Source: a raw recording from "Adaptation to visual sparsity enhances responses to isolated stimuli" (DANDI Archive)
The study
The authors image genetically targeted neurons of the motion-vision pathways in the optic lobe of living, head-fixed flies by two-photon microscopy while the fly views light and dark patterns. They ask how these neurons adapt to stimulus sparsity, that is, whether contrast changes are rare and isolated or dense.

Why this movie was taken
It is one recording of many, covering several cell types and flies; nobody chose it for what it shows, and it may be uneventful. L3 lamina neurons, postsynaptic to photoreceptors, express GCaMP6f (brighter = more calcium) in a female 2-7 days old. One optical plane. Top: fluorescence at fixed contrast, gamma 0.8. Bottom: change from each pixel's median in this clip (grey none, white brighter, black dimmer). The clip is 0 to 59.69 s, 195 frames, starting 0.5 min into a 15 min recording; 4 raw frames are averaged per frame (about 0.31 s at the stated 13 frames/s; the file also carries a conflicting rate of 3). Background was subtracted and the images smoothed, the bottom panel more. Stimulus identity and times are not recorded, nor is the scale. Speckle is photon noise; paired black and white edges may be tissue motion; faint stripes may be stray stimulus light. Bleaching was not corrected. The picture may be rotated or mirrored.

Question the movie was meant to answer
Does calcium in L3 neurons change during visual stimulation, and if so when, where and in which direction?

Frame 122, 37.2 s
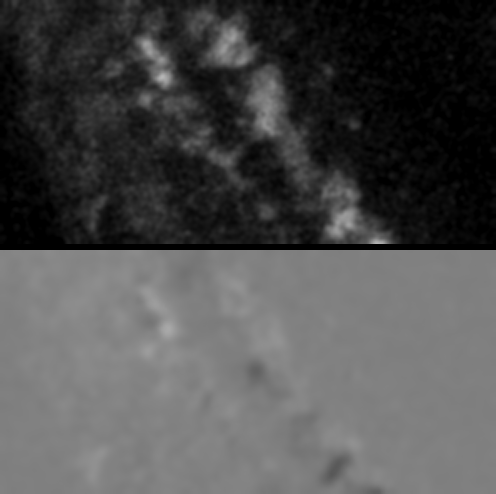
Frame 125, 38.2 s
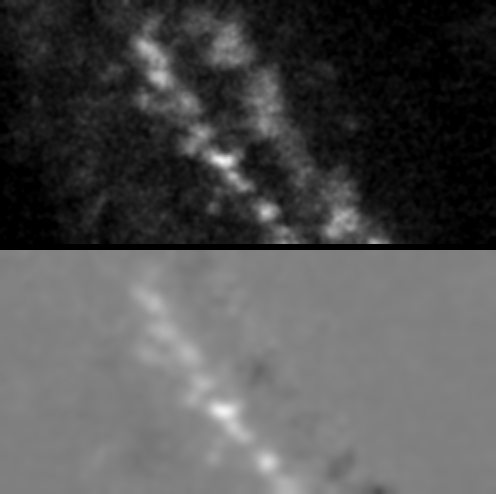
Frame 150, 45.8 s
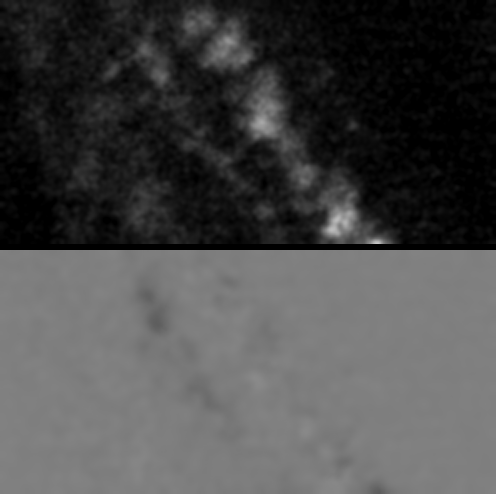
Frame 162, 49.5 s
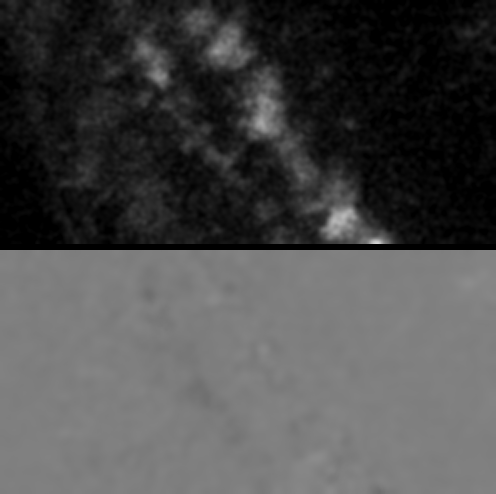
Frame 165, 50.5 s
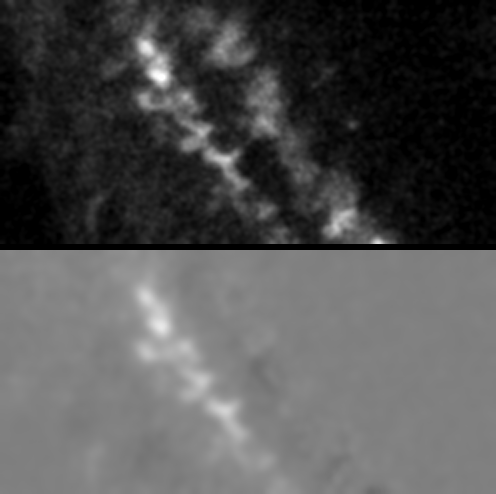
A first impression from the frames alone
L3 terminals sink slowly below resting calcium between responses, in several episodes. GCaMP6f in these terminals falls below its median at about 33.8-36 s, 43.4-47 s and 52.3-57.2 s, by up to nearly a third, and returns near median in between. Fainter dips are visible near 5-7 s and 15.1 s, so the later ones look deeper. The adjacent side process and broad band are largely spared, and the opposite end of the row stays at rest level. The last dip deepens over about 4 s, too slow for a fast light-on transient or simple rebound. L3 is inhibited by light-driven histamine, so the dips could be a slow tonic readout of local brightening, inhibition from stimuli in neighbouring columns, or a drift in gain or state. A dip does not prevent a strong response at 57.8 s. If real, L3 calcium in light is not at its floor and can carry slow decreases as well as dark-driven increases.

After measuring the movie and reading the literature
L3 resting calcium shifts locally between responses
Between strong visual responses in one fly, calcium at some L3 nerve endings settled a quarter to a third lower than in earlier quiet periods while the last endings in the row changed less, but without a stimulus record it is unknown whether this is suppression below true rest or an ordinary shift of a light-dependent level.

The decisive tests cannot be run: there is no stimulus log, unstimulated baseline, red reference or access to the other 14 minutes. What follows describes one fly and three episodes.

Light inhibits L3 neurons and darkness excites them (PMC8967382). In this minute large pulses cross threshold near 10.5, 17.8, 27.1, 28.6, 37.5, 49.8 and 57.5 s. Between later pulses some terminals darken. Of 11 automatically found sites, 7, 10 and 7 average more than 15% below clip median in the three named episodes, and 5 do so in all three. The three bright-end sites are about 31-35% down in the first two episodes and 16-28% in the third, and each time lie below every earlier quiet period, also after division by the broad band. In the cleanest fall, from 41-42 to 44-46.5 s, they lose 44-50 points, the opposite end 7-10, and the band ROIs change by -4 to +8. This is more than noise and unlikely to be field-wide dimming.

Several details of the original report do not hold. The opposite end dips 11-19% in two episodes. Nothing exceeds median at 47.3-48.3 s: bright terminals are still about 10% low and mid-row 25-35% low. Mid-row floors slide down almost in order and the lower band dims. Decay into the first and third dips mostly takes 0.5-1.2 s; only the last deepens slowly.

The median is not the main cause. Early quiet levels lie only 1-8% below it at most sites, so I dropped my first view that it was. Image pattern at the bright end is preserved (r 0.98), but reduced contrast and a 2-pixel centroid change in the third dip leave some local focus change possible.

The preferred reading is that each part of the row has a light- or history-dependent resting level that moves over seconds. The movement is seen; its cause is inferred. 'Below rest' is unproven because earlier levels could have been raised by preceding stimulation. In another L3 fly the whole row falls over about 20 s from dense activity to a low level. The local pattern was not established in either of two other L3 flies, and low states also appear in Mi1, where motion is larger.

The nearest opened paper, PMC8967382, already shows sustained, luminance-dependent L3 terminal calcium. Only the local, seconds-long shift between pulses is left over, and ordinary local input could explain it. The source paper could not be read beyond its abstract.

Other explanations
1. Active suppression below the unstimulated level, by local brightening (histamine) or surround inhibition, about 20%. For: locality; bright-end floors below all earlier gaps; full response follows. Against: no unstimulated baseline or stimulus log, so the needed test cannot be run.
2. Bleaching, focus or local tissue motion as the main cause, about 12%. For: mid-row floor order rho -0.89 and -0.94; lower band declines; T traces correlate 0.3-0.5 with tiny y shifts; whole band -6 and -7% in the first two dips; bright-end image contrast falls with a small positive offset (slope 0.67-0.68, intercept 34-51) and its centroid moves 2 enlarged px in the third. Against: pattern r 0.98 and width nearly constant, T recovers, band steady during the 41-46 s fall, shifts sub-pixel (sd 0.09 and 0.47 enlarged px). Local axial motion is not excluded.
3. Behavioural or neuromodulatory gain state, about 5%. Uncorrelated T and O ends argue against a row-wide state; behaviour is not recorded.
4. Undershoot scaling with the previous pulse, about 3%. Floor-area rho over six gaps: T1 -0.37, T2 +0.20, M1 -0.09, M2 -0.03, M3 -0.83, O1 -0.43. M3 fits the idea, T2 does not; n=6 is too few.

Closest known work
Nearest: PMC8967382 (opened). GCaMP in L3 axon terminals; sustained OFF responses, plateaus varying with luminance, little adaptation, and most of the range used for luminance. Same: L3 terminal calcium holds graded sustained levels. Different: controlled full-field steps and flashes with averaging, F0 = mean of whole trace (values below F0 are expected), no passage read on spontaneous-looking local dips between responses. Left as new: only that neighbouring parts of one row shift their between-pulse level separately, which local visual input could explain.
PMC11450186 (opened): L3 GCaMP6f to gratings and edges; no local slow dips in passages read.
PMC7485980 (opened): L2 light flash gives a transient decrease then sustained increase; different cell and speed.

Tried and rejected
Tests the claim needs but that cannot be run here: alignment to stimulus log, unstimulated baseline, red reference for axial motion, the other 14 minutes.
Run and reported: site counts and band normalisation, bright-end focus/shape, motion in other movies, regression, decay fits and maps, undershoot. Band regression leaves T1/T2 residuals of -15/-18, -8/-12 and -6/-8% in the dips, but mid-row only -5 to +2, -9 to -13 and -1 to -4%, so mid-row dips one and three are mostly absorbed; the regression can also remove real slow signal.
PROCESSING: four-frame averaging and smoothing cannot create changes lasting seconds, but they blur neighbouring sites, which contributes to their covariation. The median-difference panel sets the apparent zero and deepens dips by several points. Per-frame background subtraction acts on the whole field, so could not alone produce local dips. Decoding from 8-bit video makes raw values approximate. The one-minute excerpt hides the longer baseline, and single-plane projection leaves axial motion open.
My first draft's view that the median caused most of the effect was withdrawn: its 10-17% estimate included the dips themselves. Checks failed and are not used. Ten searches (8, 9, 12, 14, 16, 19, 21, 25, 29, 31) found no report of local slow L3 dips; weak evidence of absence.

